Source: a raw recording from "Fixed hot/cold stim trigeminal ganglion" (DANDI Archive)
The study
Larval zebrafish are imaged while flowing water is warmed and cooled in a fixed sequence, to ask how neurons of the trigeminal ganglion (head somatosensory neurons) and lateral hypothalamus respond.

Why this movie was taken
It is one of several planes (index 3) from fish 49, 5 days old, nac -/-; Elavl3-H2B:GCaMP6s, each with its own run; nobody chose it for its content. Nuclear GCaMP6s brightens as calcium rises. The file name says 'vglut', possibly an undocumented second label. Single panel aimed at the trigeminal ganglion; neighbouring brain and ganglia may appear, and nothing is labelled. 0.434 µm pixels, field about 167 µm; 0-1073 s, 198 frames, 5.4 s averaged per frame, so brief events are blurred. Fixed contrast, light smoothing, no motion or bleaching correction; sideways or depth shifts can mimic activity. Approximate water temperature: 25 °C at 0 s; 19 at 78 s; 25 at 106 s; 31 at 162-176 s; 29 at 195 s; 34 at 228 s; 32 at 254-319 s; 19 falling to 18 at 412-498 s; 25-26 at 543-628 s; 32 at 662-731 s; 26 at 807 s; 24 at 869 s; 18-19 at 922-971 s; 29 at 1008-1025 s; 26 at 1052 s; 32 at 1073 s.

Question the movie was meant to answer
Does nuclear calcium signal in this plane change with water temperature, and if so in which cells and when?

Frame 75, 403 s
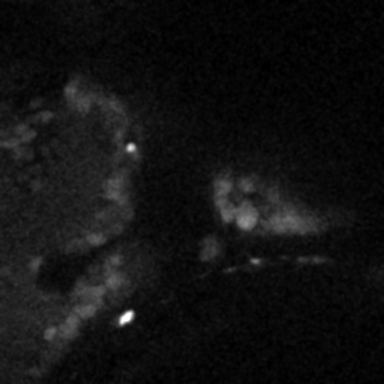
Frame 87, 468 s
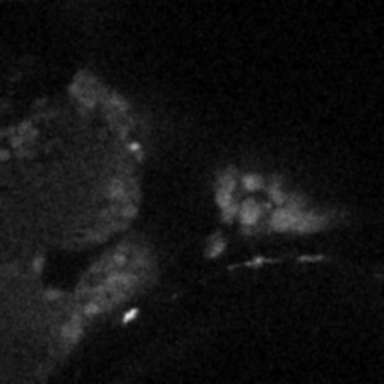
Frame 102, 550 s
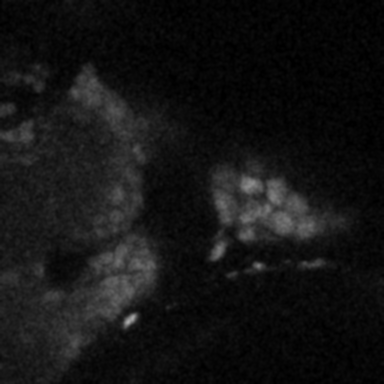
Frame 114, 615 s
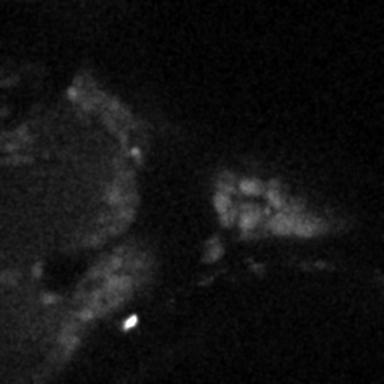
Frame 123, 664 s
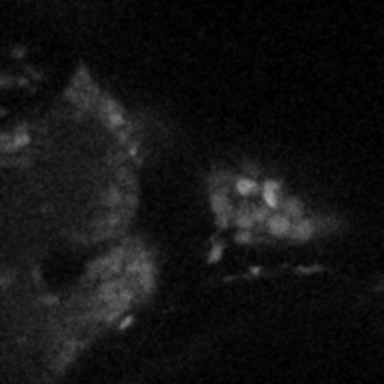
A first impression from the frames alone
A brain neuron fires while the water is cooling and goes quiet in held cold. Seen: the nucleus flares at about 26 °C on the long fall from 32 °C (365-376 s) and decays before the cold plateau. It brightens again near 27 °C (795-817 s) and when cooling resumes from 24 °C (871-888 s). It is near background through both 18-19 °C holds, and its neighbours stay steady. Established: nuclear GCaMP6s lags and outlasts spikes, so firing was earlier and shorter than the signal. Inference: the cell reports falling temperature with adaptation, or the loss of warmth, because it started at several different absolute temperatures. The trigeminal cells in this plane show no matching cold input, so its drive must come from elsewhere. Caveats: the 44-54 s event may be a neighbouring nucleus, because position there is hard to match. The cell stayed quiet in the short 29 to 26 °C cooling.

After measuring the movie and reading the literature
A brain cell that flares as water cools
In one zebrafish larva, a small brain-cell nucleus lit up on all four long coolings of the water and on none of seven warmings, and one neuron in a second fish flared on the same four coolings; what the cell actually reports was not tested.

As the water cooled, one small nucleus in a brain lobe lit up, then faded in steady cold. It did so on four of four long coolings and on none of seven warmings. The flares peaked at 49, 375, 811 and 887 s, at 22 to 26 °C, and their centres agree within 1.4 µm, so the early event the first reader doubted is most likely the same cell.

Two tests could not be run. Neighbouring planes do not reach the cell at the right times, and no behaviour was recorded. Four further short coolings brought no flare, but the lobe was then mostly at another depth, so the statement that the cell ignored the 29 to 26 °C cooling cannot be upheld.

Depth was the main worry, because temperature moves the tissue. Matching the surrounding lobe, with the nucleus left out, shows that all seven warmings were seen at similar depth: 0 of 39 matched warming frames are bright, against 24 of 52 cooling frames. Averaging 13 raw frames over 5.4 s blurs onset and hides brief twitches, but cannot place four flares on cooling. Registration and the fixed display contrast are also poor explanations, since neighbours stay steady and the signal stays below the display ceiling. No other nuclei flared in the same frames, which weakens an arousal account without excluding it.

Four events are few: shifting the trace in time gives p = 0.01 to 0.04. The best independent support is one neuron in fish 53 with a similar course (r = 0.61; shifted maximum 0.35). Across the five other movies, the four-cooling search gave two hits, or three with frame times moved by half a frame, against 1 in 40 and 4 in 75 shifted controls. Fish 50 gave none.

What the cell reports is open. Held cold alone does not drive it. Falling temperature with adaptation, or cooling limited to about 28 to 21 °C, both fit. The second fits this cell better, but was chosen afterwards, and the fish 53 cell favours the first. The third flare also peaks about 5 s after the steep cooling ends. Rates were too alike to test rate coding. The cell's input was not tested.

Cooling-responsive neurons are already described across the larval zebrafish brain (PMC10310322). What remains is one well-resolved cell in one fish, with one clear counterpart in another: a new case of a known kind.

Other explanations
1. Depth or focus change showing a steadily bright nucleus (under 5%). For: tissue moves with temperature. Against: 0 of 39 depth-matched warming frames bright.
2. Movement, arousal or flow change during cooling (about 12%). For: behaviour and flow were not recorded and 5.4 s averaging hides twitches. Against: no extra frame jitter (0.46 against 0.50 px), no co-active nuclei, no response to warmings.
3. Chance timing of four spontaneous events (about 5%). For: only four events, p = 0.01-0.04. Against: a similar trace in fish 53, r = 0.61 against a shifted maximum of 0.35.
4. Temperature-range code regardless of direction (about 3%). r = 0.38; dark on warming through the range.
5. Direct effect of temperature on the indicator (under 3%). It would brighten neighbours too.
6. Two adjacent cells merged for event 1 (about 10%, not exclusive of the above). Centroids agree within 1.4 µm.

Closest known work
PMC10310322 (eLife 2023; passages opened) is nearest. In larval zebrafish brains with a slow nuclear calcium indicator it reports a cluster most responsive to cooling over slow timescales, enriched in forebrain, and one excited by cold in hindbrain and midbrain. Same: neurons driven by falling temperature. Different, and all that is left as new: one cell followed through long ramps and holds between 18 and 34 °C, silent in held cold, in an unidentified lobe near the trigeminal ganglion.
PMC12151342 (passages opened): neurons mixing temperature and movement in larval zebrafish; relevant to the movement rival.
PMC13171105 (passages opened): mouse spinal neurons selective for skin cooling; another species and level.
PMC5985529 and PMC10849091: requested, not in the open collection, so unchecked.

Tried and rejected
Depth artefact: rejected. Jitter and co-activation: none found. Same cell in planes 2 and 4: could not be run (match 0.36 for plane 2; plane 4 matches at 0.81 only in warm frames).
Search for four-cooling cells: its windows were set after seeing this trace, so the main movie's hit is not independent. The other five movies gave 2 hits or 3 (frame times half a frame earlier), against 1 in 40 and 4 in 75 shifted controls. The second hit in the main movie under a check shows this sensitivity.
Three-cooling candidates: dropped; shifted controls often give one or more (up to 4 in plane 4). Correlation peaks in other movies: not used as proof, since best-pixel values lie within the shifted range except marginally in fish 53, at another pixel (0.671 against 0.664).

